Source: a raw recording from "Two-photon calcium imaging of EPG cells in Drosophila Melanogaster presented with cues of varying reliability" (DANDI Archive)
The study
The authors image EPG neurons, the head-direction (compass) cells of the Drosophila central complex, in head-fixed flies walking on an air-supported ball, and ask how the reliability of visual and wind cues shapes the head-direction signal and how cues are combined and learned.

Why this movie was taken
It is one of many recordings in the collection, not chosen for what it shows. A bright stripe rotated around an adult female (60D05/GCaMP7f) in open loop, independent of her turns; its speed, direction and position are not in the file. GCaMP7f brightens with calcium, a proxy for activity. The protocerebral bridge, a row of glomeruli in which each half maps the full circle of directions, runs across the frame. Top: two-photon fluorescence, mean of 12 planes, so depth is lost. Bottom: rise above each pixel's 20th percentile in this clip, smoothed; leftover brain movement also shows there. 138 frames, 0 to 29.88 s, about 0.22 s apart (two volumes averaged per frame); rigid motion correction; fixed contrast; possibly rotated or mirrored; scale not recorded. Cumulative heading (degrees): 0 at 0 s, -7 at 6 s, -56 at 10 s, -222 at 15 s, -382 at 20 s, -485 at 24 s, -351 at 27 s; later values not given.

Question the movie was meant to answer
Where along the bridge is EPG activity, does it change over time, and how does any change relate to the fly's turning while the stripe rotates independently?

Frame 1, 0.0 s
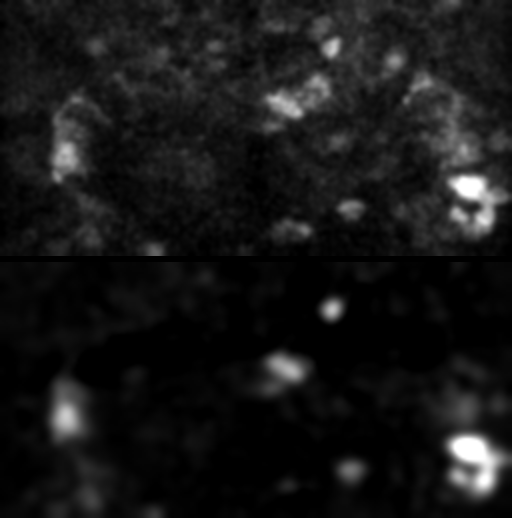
EPG neurons, the fly's compass cells, take input in the ellipsoid body ring and send axons to the protocerebral bridge. From other work, recurrent excitation and broad inhibition keep one patch of the ring active. The bridge shows that single direction twice, once per half, because neighbouring ring wedges project to alternate halves, so the copies are sampled only 22.5° apart (PMC9477501). Turning signals, carried partly by PEN neurons, push the activity around (PMC5440168), while ring neurons bring visual input that can pin it to a landmark. Here the stripe rotates regardless of the fly's turns, so self-motion and vision can disagree, and the bump's movement should hint at which cue has more influence.

At the start, EPG calcium is concentrated in two places on the bridge: the lateral end of one half and a patch near the midline in the other, while the arms between, and the other half's own lateral end, are dim. A lateral end paired with a medial patch of the opposite half is what one direction near the point where each half's map wraps around should look like, so these are probably copies of one bump rather than rival headings. The brightest cluster lies beyond the dim lateral end, off the bridge; it and the small round spots may be cell bodies, or a movement or scan-start effect. One frame cannot show what drives the bump.

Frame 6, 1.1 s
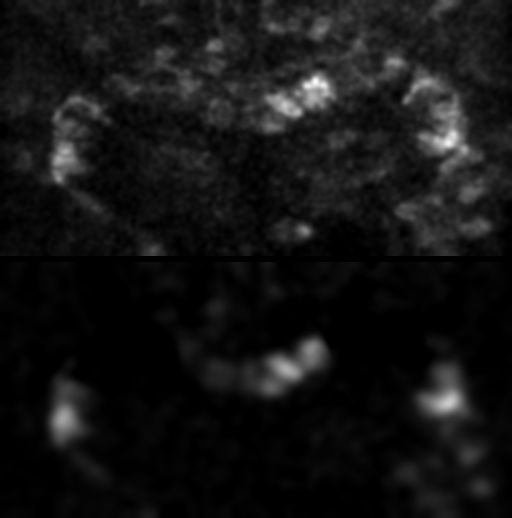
The EPG bump is broadening and starting to shift across the wrap-around point of the map. One lateral end remains active but loses about 30% of its signal between 0.2 and 1.1 s, while the opposite lateral end climbs steadily from about 0.4 s and roughly triples. At the midline, faint calcium spreads from the active patch across into the other half's most medial cells. Those medial cells and the climbing lateral end represent neighbouring directions just beyond the wrap, so together they are probably one leading edge, recruited by local excitation. A glomerulus on the other side of the midline patch also joins, so the bump widens both ways and its centre moves only about 25°.

The fly turns by no more than about 10° in the first two seconds, so a large turn is an unlikely cause; stripe input or spontaneous drift could be, but the stripe's position is unknown.

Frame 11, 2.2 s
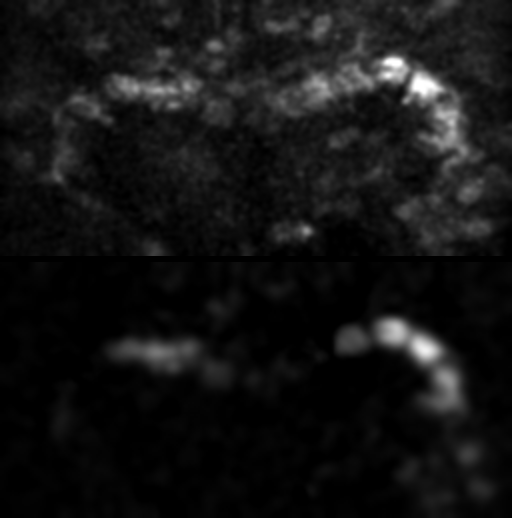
The EPG bump crosses the wrap-around point and travels on into the arms. At 1.3 s one half's lateral end leads, matched by the other half's most medial cells. By 2.2 s the lead has passed inward to two glomeruli in that lateral arm while the lateral end has dropped to half, and in the other half calcium has left both the far lateral end and the midline and gathered in the medial arm. Both copies thus move the same way along the bridge, which supports one bump read out twice.

Around 1.5-2.0 s, activity is weaker and spread over nearly the whole bridge, including glomeruli between the old midline patch and the new peak, before it sharpens again. Slow GCaMP7f decay behind an advancing bump could explain this, as could a new bump growing while the old one fades; inhibition is probably at its loosest here.

The shift covers about 85° in 0.9 s, roughly 100° per second. The fly's sampled heading changes by only about 1° between 1 and 2 s, so visual drive through ring neurons is more plausible than self-motion, though spontaneous drift remains possible.

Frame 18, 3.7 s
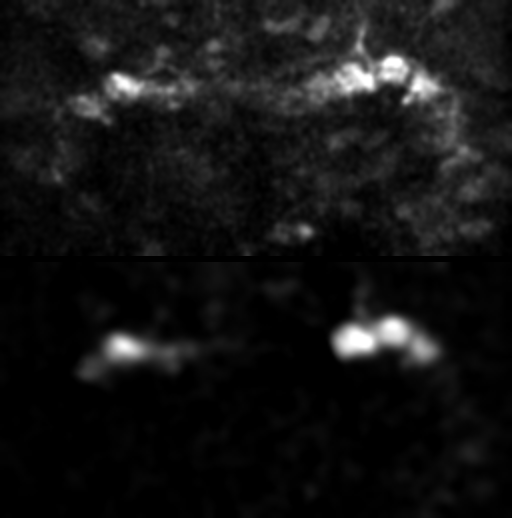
The EPG compass estimate keeps moving the same way, by one to one and a half glomeruli, while the bump becomes narrower and stronger. In one half, the lateral end fades first; by 3.1 s the neighbour nearer the midline has risen sharply, and the former lateral peak then dims gradually. In the other half, a broad medial band gives way to a peak farther out, with weak recruitment beyond it. Both copies therefore move together, as expected if visual or PEN input shifts excitation and inhibition suppresses the trailing cells. A neurite joining the newly active glomerulus also brightens, from about 3.5 s, probably an EPG fibre.

The shift is about 50-75° in 1.5 s, some 30-50° per second. Over the same seconds the fly's heading rises 15° and falls back 21°, so a sustained turn cannot account for it; stripe drive remains plausible but unproven.

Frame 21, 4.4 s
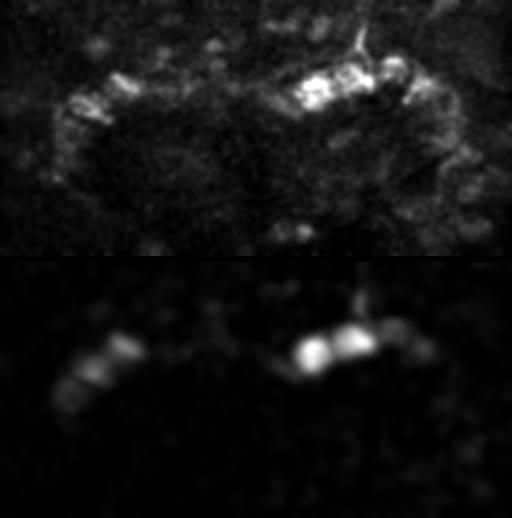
The EPG compass estimate takes another step of about one glomerulus in the direction it has followed since 2.2 s. After a pause until 3.9 s, a new glomerulus on the midline side lights up in the stronger half by 4.1 s and slightly exceeds its still-bright neighbour by 4.4 s, while the two lateral glomeruli fade. In the other half, the peak dims as calcium rises in the two glomeruli farther out. The matching shift again fits one bump read out twice.

The trailing glomerulus dims as the leading one is recruited, so inhibition probably silences EPG cells behind the bump, with remaining glow partly GCaMP7f decay. The weaker copy is now spread over three glomeruli; uneven expression, imaging depth or unequal drive to the halves could explain this.

The step averages roughly 65-80° per second, faster than before. The fly's heading, sampled each second, drops by 21° between 3 and 4 s and is nearly still from 4 to 5 s, so the step does not follow a turn of its own size. Sustained one-way movement favours the rotating stripe over random drift.

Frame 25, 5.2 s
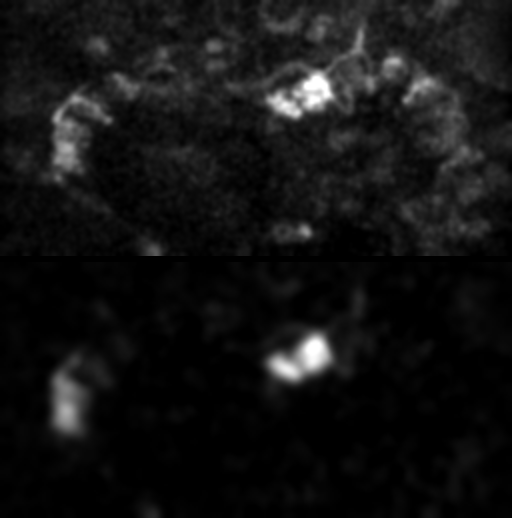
The EPG compass estimate moves about one more glomerulus in the same direction, bringing it back toward the wrap-around point where it began. In the stronger half, calcium in the trailing glomerulus collapses mostly by 4.8 s while the bright one nearest the midline rises; by 5.2 s it reaches about 80% of its still-brightest neighbour. In the other half, calcium leaves the two glomeruli nearer the midline and gathers at the lateral end. That copy's earlier three-glomerulus spread was therefore probably a transitional state, with inhibition and GCaMP7f decay now clearing the trailing cells.

The neurite joining the silenced glomerulus does not fade with it: it stays near its peak until about 5.0 s, although the glomerulus has lost more than 80% of its signal. It may be an EPG fibre serving that direction in which calcium clears more slowly.

The step averages about 60° per second. Sampled headings stay within about 30° over 0-6 s, so continued one-way motion still favours the stripe as driver. Because the bump left by crossing the wrap, its return completes nearly a full circuit.

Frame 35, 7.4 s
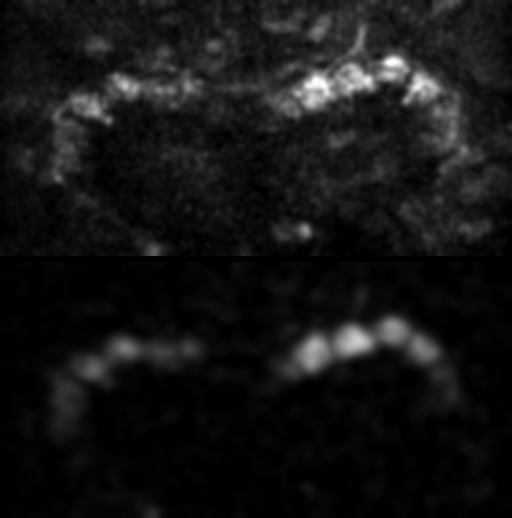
The EPG compass estimate stalls near the wrap-around point, then moves back the way it came. By 5.7 s, activity has settled in the bright glomerulus nearest the midline in the stronger half (the first, counting outward; a dimmer one lies on its midline side) and in the lateral end of the other, and it stays there through 6.3 s. From 6.6 s, the second glomerulus leads and the stronger copy spreads outward until the third leads from about 7.2 s, while the other half's lateral end fades and calcium builds toward the midline. Both copies thus still shift together.

Recruitment through neighbouring glomeruli favours a sweep over a jump here. The shift covers about 110° in 1.1 s, and the copies become broader and dimmer. GCaMP7f decay can explain the trailing glow, but active cells ahead of the peak suggest weaker inhibition or a rapidly moving drive.

The reversal coincides with a turn: heading falls 35° between 6 and 7 s, then only 4° by 8 s. In a closed-loop recording from another fly of this study, turns of this sign move the bump this same way along the bridge, so PEN input may have set the direction, although the turn is much smaller than the shift. A changing or briefly hidden stripe remains possible.

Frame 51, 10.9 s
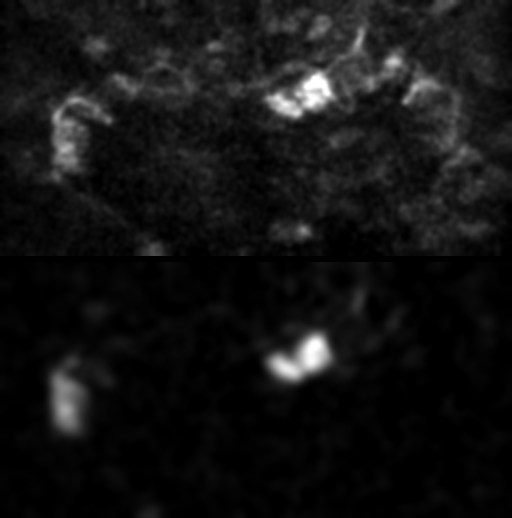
The EPG compass estimate finishes its outward shift, reverses by 9.2 s and returns to the wrap-around point. The last part of the departure is not a clean sweep: at 7.6-7.9 s weak calcium covers the stronger half's whole arm and the second glomerulus briefly leads again, before the fourth and fifth grow in place and dominate by 8.5 s as the second fades. A new peak probably wins over the old one as inhibition recovers. The third and fourth then lead at 9.2 and 9.8 s, before the bump sweeps through the second and sharpens onto the first two by 10.9 s. The other half shifts toward the midline, then back to its lateral end, keeping the copies matched.

The final sweep covers about two glomeruli in 1.1 s, nearly 90° per second. Inhibition probably silences the trailing cells; the neurite joining the third glomerulus dims later than it does, perhaps through slower calcium clearance.

Turning does not match this course. The fly turns 17° one way between 8 and 9 s, then 27° and 58° the other way over the next two seconds, while the bump keeps to one direction from about 8.5 s. Stripe drive is the likelier cause of the return.

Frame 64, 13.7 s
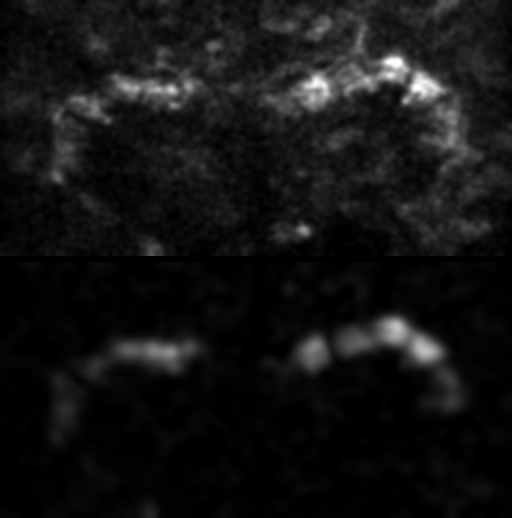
The EPG compass estimate settles deeper into the wrap-around point, then leaves it in a way that looks more like a jump than the earlier sweeps. By 11.8 s, calcium in the stronger half concentrates in the first glomerulus as the second fades, while the other half's lateral end brightens. The second recovers by 12.2 s and leads at 12.9 s. At the same time the stronger half's lateral end, which lies just across the wrap, rises to about half its later maximum, so the bump is loosening in both directions rather than simply turning back. Weak calcium then appears across distant glomeruli; by 13.7 s the fourth and fifth lead while the second persists. The other half shifts from its lateral end to its medial arm, so both copies still match.

The third glomerulus led earlier but never does here, so a new bump probably grows as inhibition on the old one weakens. A fast sweep blurred by averaging and GCaMP7f decay remains possible.

The main relocation, roughly 110° within 0.8 s, far outpaces the fly's turning of about 24° per second between 12 and 14 s. Stripe input probably sets the new place, with the turn perhaps biasing the direction.

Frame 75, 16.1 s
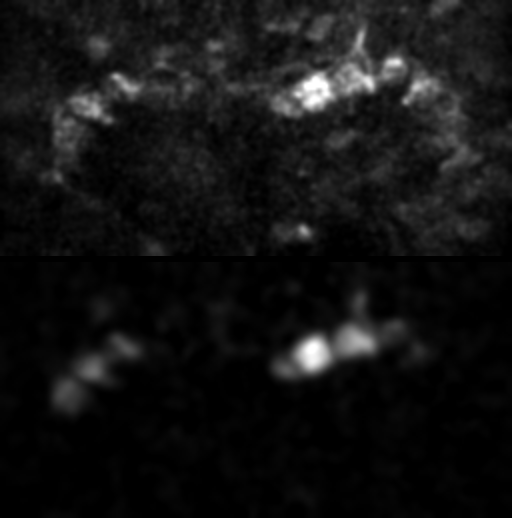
The EPG network resolves the competition seen at 13.7 s in favour of the new bump, then moves that bump back toward the wrap-around point. In the stronger half, calcium in the old second glomerulus has nearly gone by 14.2 s as the fifth brightens, as expected if the growing bump recruits inhibition that silences its rival. The lead then passes to the fourth by 14.8 s and the third by 15.3 s, pauses, and reaches the second by 16.1 s. The other half's activity moves from its medial arm toward the lateral end, so the copies still match.

The third glomerulus lights strongly here, so poor labelling cannot explain why it never led on the way out; this favours the jump. Its neurite brightens later, from 15.3 s, and outlasts its peak, supporting slow calcium changes in that fibre.

The return averages about 50° per second, yet the fly turns only about 8° in total between 14 and 16 s. Self-motion is therefore an unlikely driver of this sweep, which points to the stripe.

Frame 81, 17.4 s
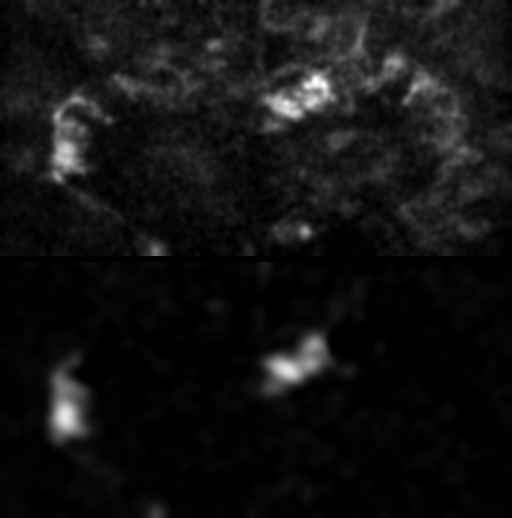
The EPG compass estimate moves back into the wrap-around point by gradual handover rather than a jump. In the stronger half, the third glomerulus is nearly silent by 16.6 s while the second stays strong. The first rises steadily, approaches the second by 17.0 s, overtakes it by about 17.2 s and clearly leads at 17.4 s as the second dims. The other half empties its medial side and concentrates calcium at the lateral end, so both copies still match. Inhibition probably narrows the bump while local excitation recruits the next cells.

The third glomerulus's neurite stays bright until about 16.8 s, again outlasting its glomerulus. A thin process leaving the newly active lateral end also brightens, as does a spot in line with it, probably an EPG fibre and perhaps its cell body.

The shift averages roughly 50° per second. The fly turns at about 30-40° per second meanwhile, but turns of this same sign accompanied bump movement the opposite way at 6-7 and 12-14 s, so self-motion probably does not drive this return. The stripe can move the bump this way, as the shift at 2.2-5.2 s suggested.

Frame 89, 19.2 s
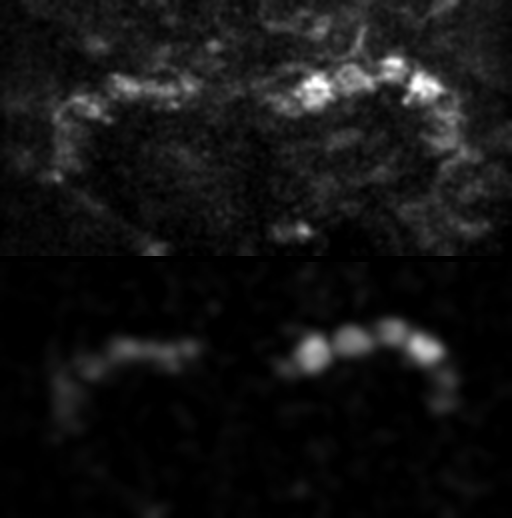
The compass again enters competition between two directions, much as at 12.9-13.7 s. The old bump first deepens into the wrap-around point, the first glomerulus leading at 17.7 s, then loosens so that the second leads by 18.3 s. Meanwhile EPG cells at the stronger half's lateral end become active at 18.1 s. Weak calcium fills the arm by 18.5 s, the fifth glomerulus then climbs and equals the second at 19.2 s, and the lateral end fades. In the other half, activity drains from the lateral end into the medial arm, so both copies match.

The third and fourth glomeruli now glow moderately but never lead, so a new bump emerging under weakened inhibition is likelier than a simple sweep. Travel inward across the wrap is less likely: the stronger half's lateral end stays below half strength and the other half's most medial cells, which should light with it, remain almost dark.

The relocation far exceeds the fly's turning of about 45° per second between 17 and 19 s. A conflict between stripe and self-motion is plausible, with the turn perhaps favouring the side on which the new bump appears.

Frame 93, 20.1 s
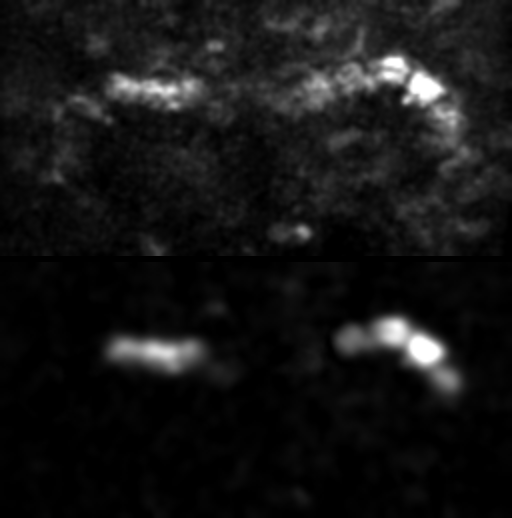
The EPG network resolves this competition in favour of the new bump, as it did by 14.2 s. In the stronger half, the old second glomerulus fades steadily and is nearly silent by 19.8 s, while the fifth brightens and the fourth follows. The third dims until 19.6 s, then recovers slightly as the winner's flank. The other half's lateral arm clears as its medial arm strengthens, so both copies match. Local excitation probably builds the new bump while the inhibition it recruits silences the rival; the remaining decline includes GCaMP7f decay.

The fifth glomerulus grows in place and the lateral end fades without leading, which favours a jump over travel through neighbouring cells. From 19.8 s the bump barely moves.

The fourth and fifth also dominated near 2.5, 8.5 and 14.3 s, about 5.8 s apart. A stripe returning periodically to the same position could cause this; with four occurrences the interval is regular, but the stripe's speed is unknown.

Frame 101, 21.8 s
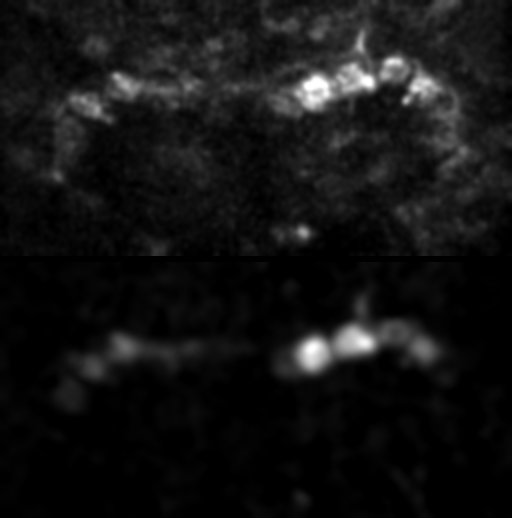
The EPG compass estimate sweeps back toward the wrap-around point, the same course it took after 8.5 and 14.2 s. In the stronger half, the third glomerulus rises from 20.3 s while the fifth drops sharply by 20.7 s. The lead passes from the fourth to the third by about 21.0 s, holds there, then reaches the second by 21.8 s. The other half loses medial calcium and recruits glomeruli toward its lateral end, so the copies still match. Neighbour-by-neighbour recruitment again indicates a sweep. The fifth glomerulus partly recovers by 21.2 s and outlasts the fourth, so more than slow GCaMP7f decay is involved, probably residual drive to the old direction.

The shift averages about 50° per second, with a pause at the third glomerulus, against turning of about 20° per second from 20 to 22 s. The second glomerulus also took the lead from the third near 4.3, 10.1 and 16.0 s. Those intervals, 5.8, 5.9 and 5.8 s, stay constant although the fly turned about 65°, 170° and 190° in them. This strengthens the case for a steadily rotating stripe; at about 62° per second it would complete a circle in that time, but its speed remains unknown.

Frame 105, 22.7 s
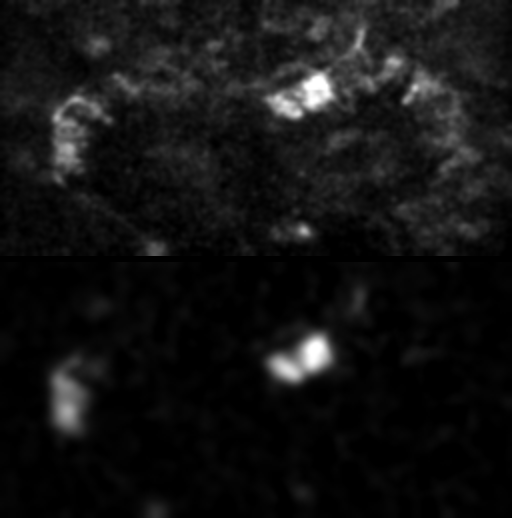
The EPG network clears the last of its old direction and narrows the bump at the wrap-around point. In the stronger half, the third glomerulus collapses and the residual fourth and fifth fade by 22.2 s, while the first climbs beside the still-leading second; from 22.5 s this pair barely changes. The other half empties its medial side and peaks at its lateral end, which still doubles between 22.5 and 22.7 s, so the bump keeps advancing even while the brighter copy looks fixed. Inhibition recruited by the growing bump probably silences the rest. The third's rapid fall shows that GCaMP7f can clear within about 0.5 s here, supporting residual drive to the fifth earlier.

The third's neurite stays bright, so its slow decline is probably local calcium clearance rather than the indicator. The spot beyond the lateral end brightens again, and faintly the thin process leading to it, as at 17.4 s, strengthening their identification as an EPG cell body and fibre.

The bump's centre shifts about 70° in 0.9 s. Similar pairs near 5.2, 10.9 and 17.0 s fit a recurring stripe position, still unproven.

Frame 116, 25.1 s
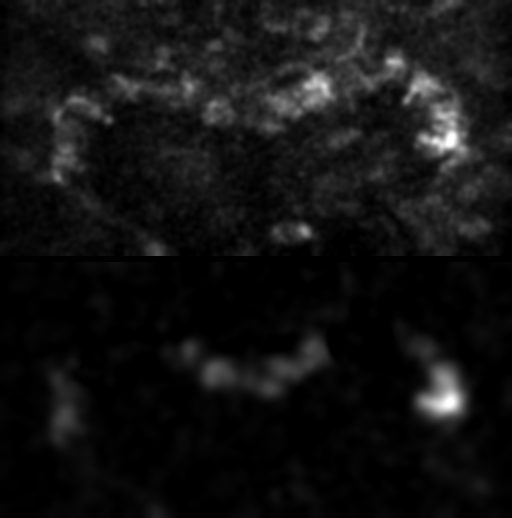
The EPG bump goes over the wrap-around point instead of falling back from it. It first deepens, with the first glomerulus leading by 23.1 s and its midline neighbour joining by 23.6 s, then loosens so that the second leads by 24.2 s. The stronger half's lateral cells, faint at 24.0-24.2 s, brighten sharply by 24.6 s and dominate with their inner neighbour by 25.1 s, as the old pair fades. Meanwhile the other half's lateral end dims and its two most medial glomeruli rise, so activity runs continuously across the midline and both copies match.

The newly active lateral and medial cells represent directions next to the old ones on the ring, so the bump is probably continuing the direction of its 20-22 s sweep. The second's recovery and the coexisting old pair still suggest that inhibition is loose during the crossing. Around 18-19 s, by contrast, the other half's medial cells stayed almost dark.

Departures near 6.6, 12.3 and 18.1 s keep the rhythm at 5.7-5.9 s, but those fell back outward while the fly turned in the negative direction. Here heading rises by 41° between 24 and 25 s. The stripe probably sets the timing, and self-motion may help decide whether the bump gets across.

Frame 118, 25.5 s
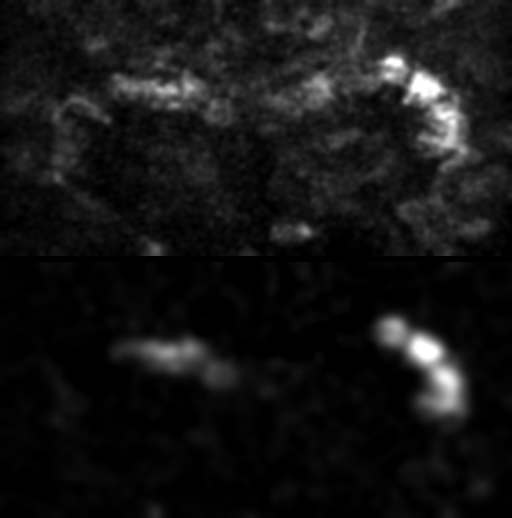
The EPG network settles on the new direction, and the bump keeps travelling inward from the lateral end of the stronger half. Calcium in the old pair near the midline largely drains by 25.3 s and is almost gone by 25.5 s, as does the other half's lateral end, probably through inhibition recruited by the growing bump. In the stronger half, the lateral end still leads at 25.3 s while the next cells inward rise; by 25.5 s one of these leads, the glomerulus beyond it has joined and the lateral end has dimmed. The other half hands activity outward from its most medial glomeruli into the arm, so both copies move the same way along the bridge.

This ordered handover supports a crossing of the wrap, with the bump continuing its 20-22 s direction, rather than a competing bump arising elsewhere.

The shift, slightly over one glomerulus in 0.4 s (more than 100° per second), comes while the fly's heading changes by only about 10° between 25 and 26 s, and in the opposite sense to the turn just before. Stripe drive, or the network completing a transition already begun, is a better explanation than turning.

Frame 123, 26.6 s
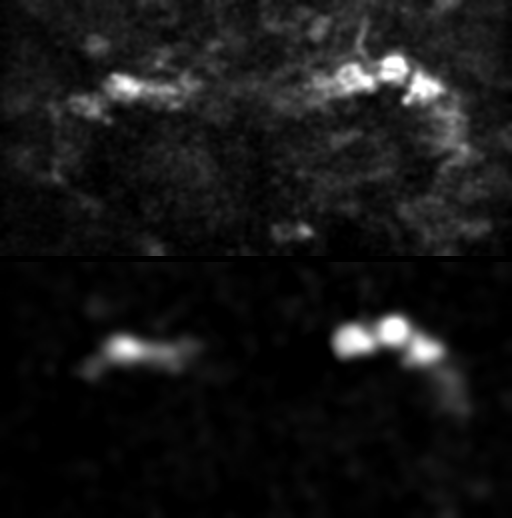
The EPG compass estimate keeps travelling toward the midline of the stronger half, handing over neighbour by neighbour. The fifth glomerulus leads until about 26.3 s while the fourth fills in beside it. The third appears faintly at 26.0 s and climbs quickly; by 26.6 s the fourth leads, the third nearly matches it, the fifth is dimming and the lateral end is weak. The other half's most medial glomerulus fades as its peak moves outward and a more lateral neighbour joins, so both copies match. Local excitation probably recruits the leading cells while inhibition clears the trailing ones. The third's neurite begins to brighten soon after its glomerulus.

The shift, between one and two glomeruli, averages roughly 70° per second, with a pause at 25.7-26.2 s. The bump took this path at 20-22 s too, when the fly turned the other way at about 20° per second; now heading is almost steady until 26 s, then rises about 100° within a second. Turning alone at a fixed sign and gain cannot explain both. With the fourth overtaking the fifth near 9.2, 15.0, 20.8 and now before 26.6 s, a rotating stripe remains the likelier driver.

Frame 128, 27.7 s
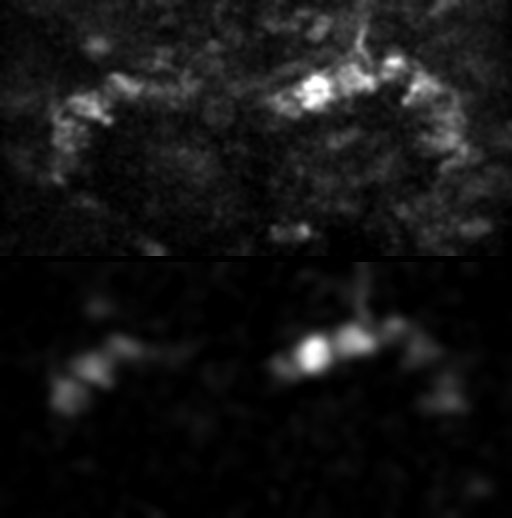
The EPG compass estimate continues toward the wrap-around point, with a hold followed by a quick handover. In the stronger half, the third glomerulus takes the lead by 27.0 s as the fourth and fifth dim. Those two partly recover at 27.3 s, as the fifth did at 21.2 s, suggesting renewed drive to the old direction. The second, almost silent at 27.3 s, leads by 27.7 s while the trailing cells fade, probably through local excitation and inhibition. The other half's activity moves from mid-arm to its lateral end, so both copies match.

Weak calcium rises again at the stronger half's own lateral end by 27.5 s. The glomerulus between it and the first on the ring, nearest the midline, stays dark, so this is more likely broad, weakly inhibited activity than the bump's leading flank.

The bump also paused at the third near 15.3 and 21.0 s, so a repeated visual position or uneven network weights could hold it there. The second overtook the third near 16.0, 21.8 and now 27.6 s. The interval is unchanged although heading rose by about 100° between 26 and 27 s, which strengthens the case for a rotating stripe; the fly's turning after 27 s is unknown.

